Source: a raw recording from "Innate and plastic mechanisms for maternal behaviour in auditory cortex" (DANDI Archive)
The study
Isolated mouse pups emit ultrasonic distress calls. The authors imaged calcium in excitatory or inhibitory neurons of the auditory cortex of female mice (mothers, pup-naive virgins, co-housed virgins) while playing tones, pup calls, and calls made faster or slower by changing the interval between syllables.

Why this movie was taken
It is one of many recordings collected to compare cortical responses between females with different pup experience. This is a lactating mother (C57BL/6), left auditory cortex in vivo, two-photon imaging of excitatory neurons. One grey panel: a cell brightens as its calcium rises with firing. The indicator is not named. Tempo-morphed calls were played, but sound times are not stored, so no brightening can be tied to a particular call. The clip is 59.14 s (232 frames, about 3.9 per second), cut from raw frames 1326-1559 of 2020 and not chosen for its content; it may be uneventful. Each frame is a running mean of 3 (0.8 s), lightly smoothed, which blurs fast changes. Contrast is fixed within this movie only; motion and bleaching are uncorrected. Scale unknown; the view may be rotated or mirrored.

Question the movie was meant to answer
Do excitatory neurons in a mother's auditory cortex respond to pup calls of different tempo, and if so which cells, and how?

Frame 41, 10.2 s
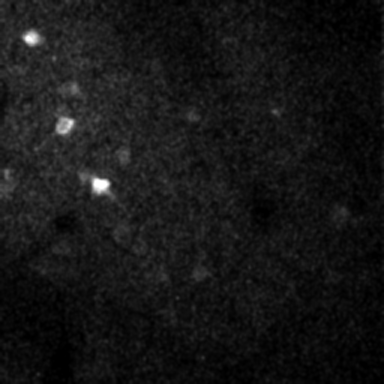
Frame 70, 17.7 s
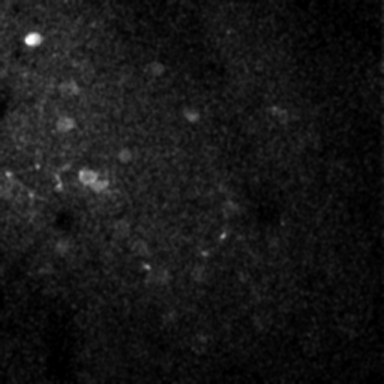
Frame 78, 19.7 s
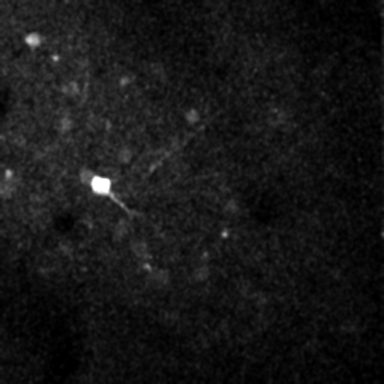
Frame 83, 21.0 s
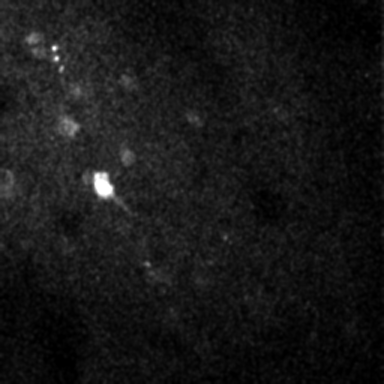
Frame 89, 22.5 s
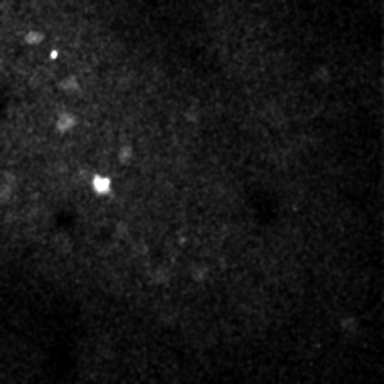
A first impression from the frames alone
Lower neuron's dark nucleus fills in after each response: possible delayed nuclear calcium. Seen: in three separate responses this neuron starts as a bright ring around a dark centre (10.2, 41.2 and 53.3 s). The centre then fills as the whole cell dims (11.8-13.3, 43.0-43.8 and 54.5-55.6 s). The first episode may do the same: a darker centre shows at 1.5 s and is gone by 3.3 s. The notes blamed a depth change each time, but random drift should not repeat the same order after each burst. Known: calcium reaches the nucleus later than the cytosol and clears from it more slowly, and some indicator can leak into nuclei, especially with long or heavy expression. Inference: the centre may be a slow nuclear signal that scales with burst size. A simpler possibility is that the rim falls to the level of a constant out-of-focus glow in the centre.

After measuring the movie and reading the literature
Neuron's dark centre brightens late, fades slowly
In one clear burst, and less surely in others, this cortical neuron's outer body lit up first while its dark centre, probably the nucleus, brightened later and faded more slowly; about half of the measured neurons in six recordings showed a similar lag, which fits known nuclear calcium behaviour.

When this excitatory neuron fired a large burst at 41 s, its cytoplasm lit as a ring around a dark centre. The centre then filled and outlasted the ring. The decisive tests of cause, a nuclear marker and a depth series, cannot be run here. So the lag is seen; its nuclear origin is inferred.

The claim of three repeats is too strong. At 41 s the centre stayed at 2330-2530 units over frames 165-169 while the cytosol fell from 3310 to 1854. At equal rim brightness the centre was 2.1 times brighter on decay than on rise. A simulated cell of fixed shape never exceeded 1.19, and false centres placed on the rim reached 1.40 at most. The 53 s episode is weaker (1.40 against a simulated maximum of 1.31) and overlaps a 2 px shift. The 10 s episode, at 1.11, is within the null. The opening episode is clipped.

Movement is the strongest rival. At 41 s, filling from 0.65 to 0.97 happened with at most 0.2 px of shift, and surrounding structure stayed as similar as between other quiet periods. The later part does move, so I claim a plateau rather than a late absolute rise. The first reader's strict test asked for a rise; a flat centre under a falling rim still argues against a constant glow, but less directly. Averaging treats centre and rim alike and cannot create the lag, though it blurs it.

Across two movies the centre beat every part of the rim in 6 of 9 events of this cell, in 3 of 3 events of one cell in another mouse, and in 1 of 6 events of a compact control cell. More widely, 12 of 25 cells and 43 of 87 events exceeded 1.2, while 13 events went the other way. Ring-like cells did so in 27 of 39 events, filled-looking cells in 15 of 46, so the effect is favoured by visible rings but not unique to them. The lag also appears during tones and in a virgin mouse, so nothing ties it to pup calls or motherhood. Mean-time maps agree in direction, but five of eight lags are no larger than differences within the rim.

The best reading is slower nuclear calcium, about 70%. It is not new biology: nuclear calcium rises last in cultured hippocampal neurons, although an uncaging study saw no delay at the envelope, and GCaMP enters cortical nuclei in vivo. The source paper could not be opened and the indicator is unnamed. The practical lesson is modest: averaging a whole soma can mix two time courses.

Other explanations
1. Depth or lateral motion, about 15% as main cause. For: 53 s has a shift up to 2.2 px, frames 168-176 about 1 px, and the event near frame 84 moves 1.3-2.7 px between matched frames. Against: at 41 s the ratio rose 0.65 to 0.97 over frames 163-167 with at most 0.2 px shift; surrounding structure at 163-166 matched 168-171 (0.57 wide, 0.54 near) at least as well as other quiet periods (0.50-0.53, 0.41-0.51) and better than a displaced period (0.40, 0.37); of events with motion at most 0.7 px, 12 of 17 exceed 1.2. My simulation used random jitter, not real or axial motion.
2. Constant out-of-focus glow as the rim falls, about 5%. Against: it allows one centre value per rim level; the centre at 41 s differs twofold, and the static fit explains 57%. It remains adequate for 10 s (static R2 0.92).
3. Overlying cytosol or a second overlapping cell with slower kinetics, about 8%. Against: similar direction in other mice. No z-stack, so not excluded. Rim quadrants reach 1.40, so cytosol itself is not uniform.
4. Clipping, averaging or excerpting, about 2%. The 3-frame mean and smoothing act equally on centre and rim, so they cannot create a lag from proportional signals; they blur its size. Clipping flattens the rim and hides rings; at matched frames for the three episodes at most 7 cell pixels were clipped, and never-clipped rim pixels gave 1.32, 1.99 and 1.66. It does affect some control-cell events (up to 75 pixels) and two tone-movie events. The clip was not chosen for content; I chose the events.

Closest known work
NEAREST: PMC9795003 (opened, matching passages): cultured hippocampal neurons, Fura-2. Same: the rise appears in dendrite, submembrane, centre, then nucleus; nuclear flux peaks at 0.6 s against 0.2 s, and is smaller. Differs: culture, chemical dye, electrical stimulation. Left as new: only an in vivo auditory-cortex example.
PMC1950097 (opened, matching passages): calcium crosses the nuclear envelope in hippocampal neurons with no measurable delay at 2.5 or 11.6 Hz. Same: somatic calcium enters the nucleus. Differs: no lag, so it speaks against the envelope as the cause.
PMC9699699 (opened, matching passages): mouse cortex in vivo; GCaMP accumulates in nuclei over weeks; beyond the optimal window GCaMP6m events are wider and slower. Same: indicator can be in cortical nuclei. Differs: compares cells, not compartments within an event.
PMC5904127 (opened, matching passages): nuclear-excluded and nuclear-filled GCaMP neurons. Same: explains indicator in nuclei. Differs: no lag within one cell in the passages read.

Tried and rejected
First crops showed the cell at the edge, replaced by registered crops. First registration failed. The 1.5-3.3 s episode dropped for clipping. An event near frame 109 dropped for motion: its two rim masks disagree, 1.38-1.53 against 0.65-0.68. One automatic mask failed and nucleus placement looked off in some other5 plots. My earlier version said 9 of 9 events of this cell support the lag; after the rim-quadrant null I keep 6 of 9 and lower the probability. Searches for an exact in vivo precedent found none, a weak negative because only titles and abstracts match.

